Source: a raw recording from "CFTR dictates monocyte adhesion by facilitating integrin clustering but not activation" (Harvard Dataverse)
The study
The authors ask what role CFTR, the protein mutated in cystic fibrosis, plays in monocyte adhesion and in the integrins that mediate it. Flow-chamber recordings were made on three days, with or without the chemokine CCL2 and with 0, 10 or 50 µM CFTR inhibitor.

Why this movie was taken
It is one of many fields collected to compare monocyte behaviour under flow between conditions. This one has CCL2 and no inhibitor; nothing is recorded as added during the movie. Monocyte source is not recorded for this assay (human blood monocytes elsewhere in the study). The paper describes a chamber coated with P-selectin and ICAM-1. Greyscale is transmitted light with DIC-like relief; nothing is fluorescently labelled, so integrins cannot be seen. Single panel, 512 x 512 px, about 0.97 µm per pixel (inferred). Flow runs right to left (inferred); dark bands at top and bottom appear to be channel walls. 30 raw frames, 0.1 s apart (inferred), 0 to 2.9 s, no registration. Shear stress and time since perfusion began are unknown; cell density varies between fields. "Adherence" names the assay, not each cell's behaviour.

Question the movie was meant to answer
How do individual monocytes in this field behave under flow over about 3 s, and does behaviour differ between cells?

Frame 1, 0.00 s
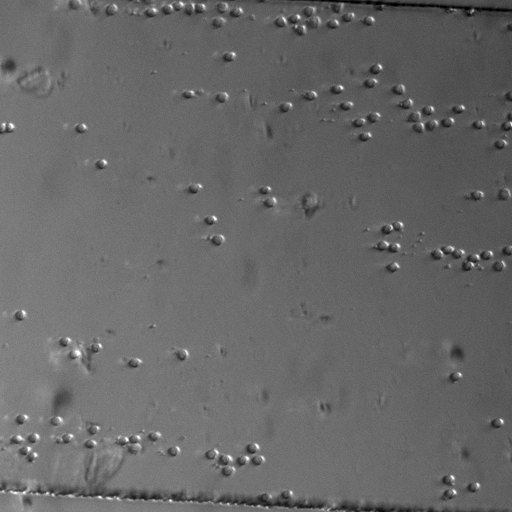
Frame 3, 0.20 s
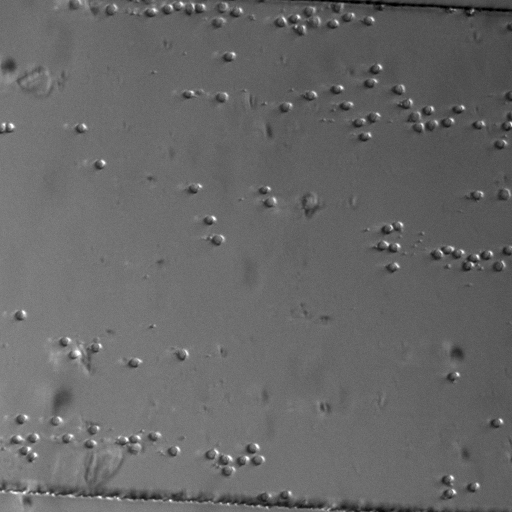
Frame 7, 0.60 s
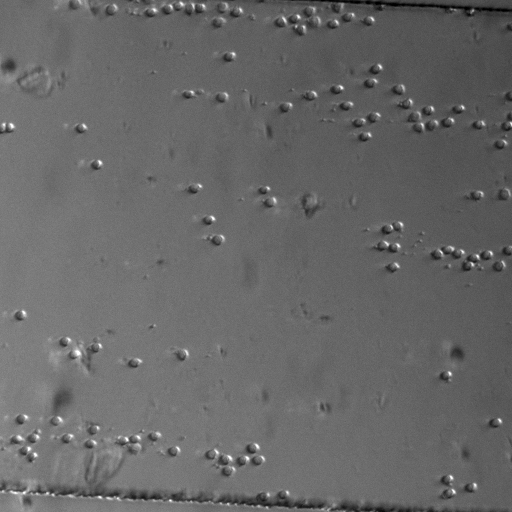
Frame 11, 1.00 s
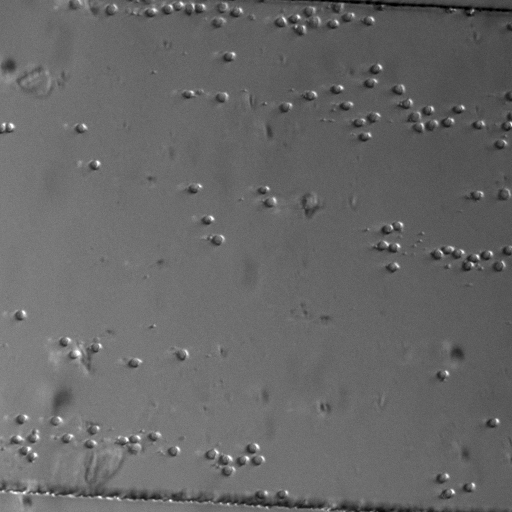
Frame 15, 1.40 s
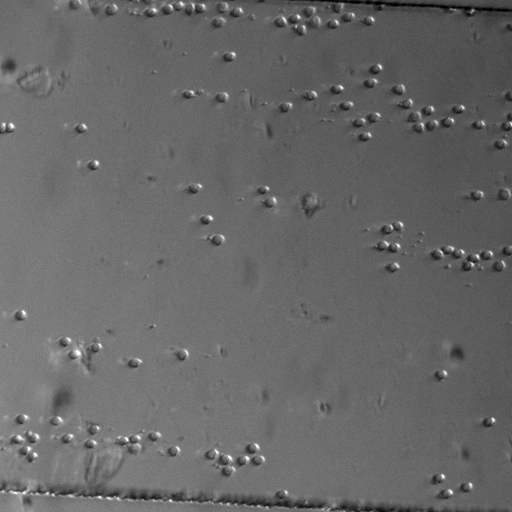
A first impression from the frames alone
Slip is two-state, and the moving minority resembles the population reported without CCL2. Seen and measured in the notes: about 90% of cells stay within 0.3 µm, the creepers move about 4-21 µm, and no measured cell lies between. The summary reports that no-CCL2 fields slip by a median of about 6 µm in 2.9 s, which falls inside this field's mover range. Inference: CCL2 may shift the fraction of cells in a holding state rather than slow every cell in a graded way, with the movers being non-responders. An arrest threshold in bond number could give the same gap without a molecular switch. Density and time under flow are uncontrolled between fields.

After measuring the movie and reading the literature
Held or rolling over seconds, leaky over longer
With the chemokine CCL2, 68 of 77 monocytes sat still for three seconds while nine rolled on, but the rollers were about twice as fast as cells without CCL2, and about one in five of the still cells that could be matched had slid downstream between two recordings of the same place.

What failed first. The finding says that the moving minority under CCL2 resembles cells without CCL2. In field 9 it does not: nine movers have a median slip of 12.4 µm against 6.3 µm, and this holds against each no-CCL2 field and at three cut-offs. The overlapping field 4 agrees; dense field 7 points the other way, not robustly. The reader's own refutation criterion is met in fields 9 and 4.

What stands. Monocytes rolling on P-selectin can be stopped by a chemokine. In field 9, 68 of 77 cells slipped less than 0.3 µm in 2.9 s, nine slipped 3 to 20 µm, and none lay between 0.3 and 3 µm, while debris was still. Without CCL2, 3 of 519 cells in two fields were held. With CCL2 plus 50 µM inhibitor, 32 of 171 were held and the movers were close to no-CCL2 cells (median ratio 0.92 to 1.14, though p=0.03 against one of the two fields). In these fields the largest change is in how many cells are held.

The held state is not absolute. Field 4 shows mostly the same place, shifted 140 px. Among 48 held cells of field 9 matched there, nine had shifted at least 2 µm downstream and none upstream; debris shifted less than 0.7 µm. Three of 55 cells held in field 4 had left. Within the field-9 movie six of 68 held cells crept above 0.05 µm/s with two patch sizes. The correlation between creep and later shift leans on four cells (rho 0.49; 0.35 or 0.29 without them). Two field-4 slow speeds did not survive the smaller patch. Intermediate slips exist in fields 7, 4 and the inhibitor field. What was done to the chamber between recordings is unknown.

Untested: cause. Neighbours share their state beyond chance, and 27 of 32 held cells in the inhibitor field sit in two patches, outlined afterwards. Coating, local flow, arrival time or cell-cell help may decide who rolls; "non-responder" cells are not shown. Integrins, shear and time are not seen, and all fields come from one day. All raw frames were used without projection, but a 3-s excerpt hides slow creep and helps empty the gap.

Rolling versus arrest, with only a fraction arresting under chemokine, is established; PMC1839892 is nearest. The source paper could not be opened. Left as possibly new, at one place, are the leaky hold and the fast residual rollers. A long recording of one field under constant flow would test the first.

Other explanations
1. Place, not cell (uneven coating, local flow, arrival time or cell-cell help). For: 50 µM field, 27 of 32 held cells in two patches outlined after seeing the data (13 movers inside; 5 held and 126 moving outside); neighbours share state beyond permutation in 4 of 4 fields tested, though fields 9 and 4 are not independent. Against: field 7 is almost uniformly held (430/451). About 50% as a large part of the mixture.
2. Intrinsic non-responders. For: no switching seen in field 9 in 3 s. Against: spatial clustering; held cells creep or leave. About 15% as main cause. Needs the same cell tested twice; cannot be run here.
3. Newly arrived cells not yet arrested. Movers look more isolated in fields 9 and 4; no arrest event seen in field 9. About 35% as contributor; needs long recordings.
4. Bond-number threshold without molecular switch: predicts the same gap and allows creep. Not separable; about 50%.
5. Different local flow or shear between fields, explaining fast CCL2 movers. Not testable; shear unknown. Neighbour number correlates only -0.13 to 0.00 with speed in no-CCL2 and inhibitor fields.
6. Drift or tracking error: excluded for field 9 by debris and by two patch sizes; occurs for single cells in fields 4 and 7.
7. Short window: 0.06 µm/s is <0.3 µm in 2.9 s, so the movie length helps make the gap look empty. Supported.

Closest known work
PMC1839892 (opened, passages), nearest: says that with chemokine only a fraction of leukocytes adhere firmly, and describes earlier human-monocyte work on P-selectin/VCAM-1 with GRO-alpha, counting rolling versus arrested cells (immobile >=20 s), arrest within seconds. Same: mixed rollers and arrested cells depending on chemokine. Differs: CCL2 and ICAM-1 here; in the passages read, no comparison of residual rollers with untreated cells and no creep of held cells.
PMC3656870 (opened): CCL2 (MCP-1) raises monocyte adhesion within 100 ms by AFM; viscous tethers. No field distributions seen.
PMC3392659 (opened): review; number and density of high-affinity integrins control arrest.
PMC13685610 (opened): same group, CCL2 and clustering.
PMC3983478 (opened): no match to the terms searched.
Left as possibly new: residual CCL2 rollers faster than untreated ones, and creep or release of held cells, each at one place.

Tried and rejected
Drift as the source of motion: rejected. Field 4 as an independent replicate: rejected. Crowding as the cause of mover speed: weak or no correlation. The field-7 mover that jumps 6 µm and then sits still is probably a tracker slip and remains in the field-7 counts. Slower movers in field 7: dropped as a claim because it depends on the cut. Elapsed time between fields 4 and 9: creep would imply about 45 to 80 s if steady, but this assumes what is to be shown, so it is not used. Projection or excerpting: all 30 raw frames were used, with no projection; but a 3-s excerpt favours an empty gap, and the cleaned set omits poorly matched and edge cells (77 of 80 automatically accepted cells in field 9; 451 of 732 detections in dense field 7), so field-7 fractions are the least safe. CCL2 field 2 and the 10 µM field were not opened (limit of five).

